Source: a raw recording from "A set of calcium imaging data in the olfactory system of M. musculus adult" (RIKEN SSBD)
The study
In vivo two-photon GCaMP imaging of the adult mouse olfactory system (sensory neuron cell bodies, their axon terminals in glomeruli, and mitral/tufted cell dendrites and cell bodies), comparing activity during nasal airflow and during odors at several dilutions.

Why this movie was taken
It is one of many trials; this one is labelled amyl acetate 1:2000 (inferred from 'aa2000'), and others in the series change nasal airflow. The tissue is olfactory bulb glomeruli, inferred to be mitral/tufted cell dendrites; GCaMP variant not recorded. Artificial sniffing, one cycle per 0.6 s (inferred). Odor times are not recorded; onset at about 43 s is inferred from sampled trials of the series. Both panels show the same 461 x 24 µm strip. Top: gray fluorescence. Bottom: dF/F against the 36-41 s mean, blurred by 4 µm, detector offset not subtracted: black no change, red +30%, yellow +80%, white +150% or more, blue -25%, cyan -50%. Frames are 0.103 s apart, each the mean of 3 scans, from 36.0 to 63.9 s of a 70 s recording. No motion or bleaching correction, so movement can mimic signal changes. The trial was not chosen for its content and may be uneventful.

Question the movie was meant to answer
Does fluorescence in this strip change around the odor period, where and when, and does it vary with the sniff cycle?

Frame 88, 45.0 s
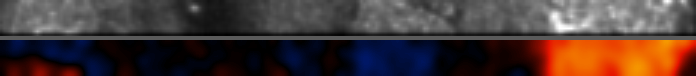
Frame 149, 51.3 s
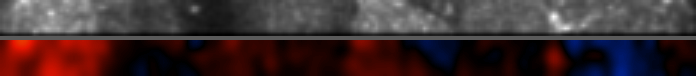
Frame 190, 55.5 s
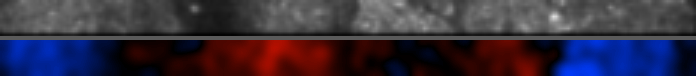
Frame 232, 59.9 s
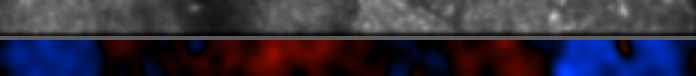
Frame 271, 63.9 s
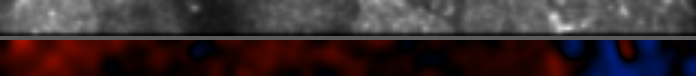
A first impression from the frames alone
Glomerulus-specific silence for over three seconds after the presumed odor end, with airflow coupling lost. Frames: the end glomerulus pulses until 54.8 s, misses the rise due near 55.4 s, and sits about 13-16% low with almost no modulation until shallow rises at 59.0 and 59.6 s. It pulsed with every sniff before odor, so even its ordinary airflow response is gone. Measurements in the notes show the grainy glomerulus keeping its weak 0.6 s rhythm, so airflow probably continued. Pulses later return gradually at their former timing. Inference: receptor adaptation to airflow drive, depressed terminals or lasting inhibition, released only after several seconds. The abrupt start, while the last odor pulse was still about +23%, is hard to explain by gradual adaptation alone unless the odor had been sustaining the response.

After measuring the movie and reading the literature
Smell-driven spot falls silent after odor ends
In one recording from a mouse's smell-processing brain area, a spot that normally flickers with every artificial sniff almost stopped flickering for about three and a half seconds when an odor apparently ended, while at least one other sniff-following spot kept its rhythm; why it stopped was not tested.

What could not be tested comes first. There is one odor trial, no valve or airflow trace, and no imaging of sensory input to this field. Odor offset near 55.1 s is inferred, and cause and repeatability are untested.

What is seen: the left-end glomerulus pulses every 0.60 s before odor (14-15 percentage points peak to peak) and more strongly during odor (28-35 points). Its last pulse peaks at 54.8 s and decays, the next is missing, and the signal settles near -20%. Modulation then is 1.9 points, about an eighth of normal, in all four quarters of the glomerulus. Shallow pulses return near 59 s and regain their former size and phase by about 62 s. An artificial 4-point rhythm added to the silent stretch is recovered, and nothing is clipped. Averaging three scans per frame cannot hide a 0.6 s rhythm that is plain in the same pixels before and after.

Three of seven regions had a sniff rhythm in both pre-odor windows. One nearly lost it (left), one kept it (grainy, 7.4 points), and one is uncertain (mid2, 3.0-3.5 falling to 1.3 points, not significant). So the claim is narrowed: another glomerulus kept the rhythm, not all others. The mid strip also stays rhythmic (4.9 points). Together these make a stopped pump unlikely, although sniff-locked movement could contribute to such small rhythms.

The reader's account needs changes. The dip is deeper than stated and incomplete as a silence. The right odor-excited glomerulus goes quiet too, though it had no measurable airflow rhythm to lose. The mid strip rises to about +27% at the same time.

The leading explanation is a loss of gain in strongly excited channels, masked while odor is present. A gap of about one pulse just after the first odor burst shows that strong activation can be followed by a pause, but burst-triggered inhibition fits as well. The airflow-increase movie of the same field shows a partial loss (7-8 of 14 points), never silence. Two results go against simple adaptation: odor pulses were stable over the last 6 s, and the mean stayed low longer after airflow than after odor.

The source paper was not readable. The nearest opened paper, PMC13066794, already reports suppression of odor-excited mitral/tufted glomeruli after offset, with others activated. What remains as new is the near-loss of clean-air sniff pulses, resolved sniff by sniff, in one glomerulus of one trial. Imaging receptor axons there at odor offset would decide between input and bulb.

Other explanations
1. Bulb inhibition or circuit OFF response (about 33%). For: mid (+27%) and mid2 (about +12%) rise as left and right fall; inverted OFF responses in mitral/tufted glomeruli, whose authors argue sensory adaptation alone cannot explain them. Against: in the airflow movie mid2 rebounds more strongly (+20 to +29%) and left pulses survive, so that rebound does not by itself silence the left; disinhibition could run the other way.
2. Airflow or sniff pump weakened near 55.2 s (about 7%). For: no airflow trace; mid2 rhythm undetected in this window. Against: grainy and mid rhythms continue and left phase is unchanged. Sniff-locked tissue movement could contribute to the small grainy and mid rhythms; that would still show a running pump, but not intact airflow drive to those glomeruli.
3. Focus shift, bleaching or display (about 3%). Against: opposite signs between regions, full left recovery, no clipping, spike-in recovered. Lower right-block correlation (0.86) leaves local focus change there less well excluded.
4. Intrinsic mitral/tufted after-hyperpolarization alone (about 2%); not separable here.

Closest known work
PMC13066794 (opened), nearest. Same: two-photon GCaMP6f of mitral/tufted glomerular dendrites in mouse; ON-responding glomeruli are suppressed after odor offset, others activate, OFF patterns are inverted and persist. Differs: 5 s odors, population vectors; the passages I read do not analyze sniff-locked pulses or airflow coupling. Left as new: near-loss of the clean-air sniff pulse itself, followed sniff by sniff, in one glomerulus of one trial.

PMC4585128 (opened). Same: prolonged odor lowers later glomerular responses, attributed to reduced peripheral input. Differs: tests later odor pulses over minutes (70% at 1 min, recovered by 6 min), not clean-air pulses in the first seconds.

PMC8059884 (opened). Same: mitral/tufted suppression usually accompanies reduced glutamate drive; cites OSN adaptation as one cause. Differs: during odor, not airflow after odor.

PMC13116878 (opened). Same: airflow contributes to basal glomerular activity. Differs: nostril plugging and slow averages.

PMC8474650 and PMC5719977 (opened): adaptation and history dependence in the bulb; no after-odor loss of airflow pulses in the passages read.

PMC7335155 (abstract only): receptor-level antagonism in mouse OSNs; not the period after odor.

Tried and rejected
Airflow failure: made unlikely, not excluded, by persisting grainy and mid rhythms; mid2 does not help. Movement or focus: unlikely from registration and signs of change. Clipping or an insensitive fit: rejected by raw levels and spike-in. Display averaging: each frame is the mean of 3 scans, about 5.8 frames per sniff, and the same processing shows 13-35 pp in the same pixels before, during and after, so it cannot create the gap; the 36-63.9 s excerpt hides whether recovery is complete and stable later. Total silence: rejected, 1.9 pp remains. Limitation to one glomerulus: not kept, the right one also goes quiet. Loss of right-glomerulus airflow coupling: not claimed, no pre-odor rhythm. A third trial was requested and is not available.

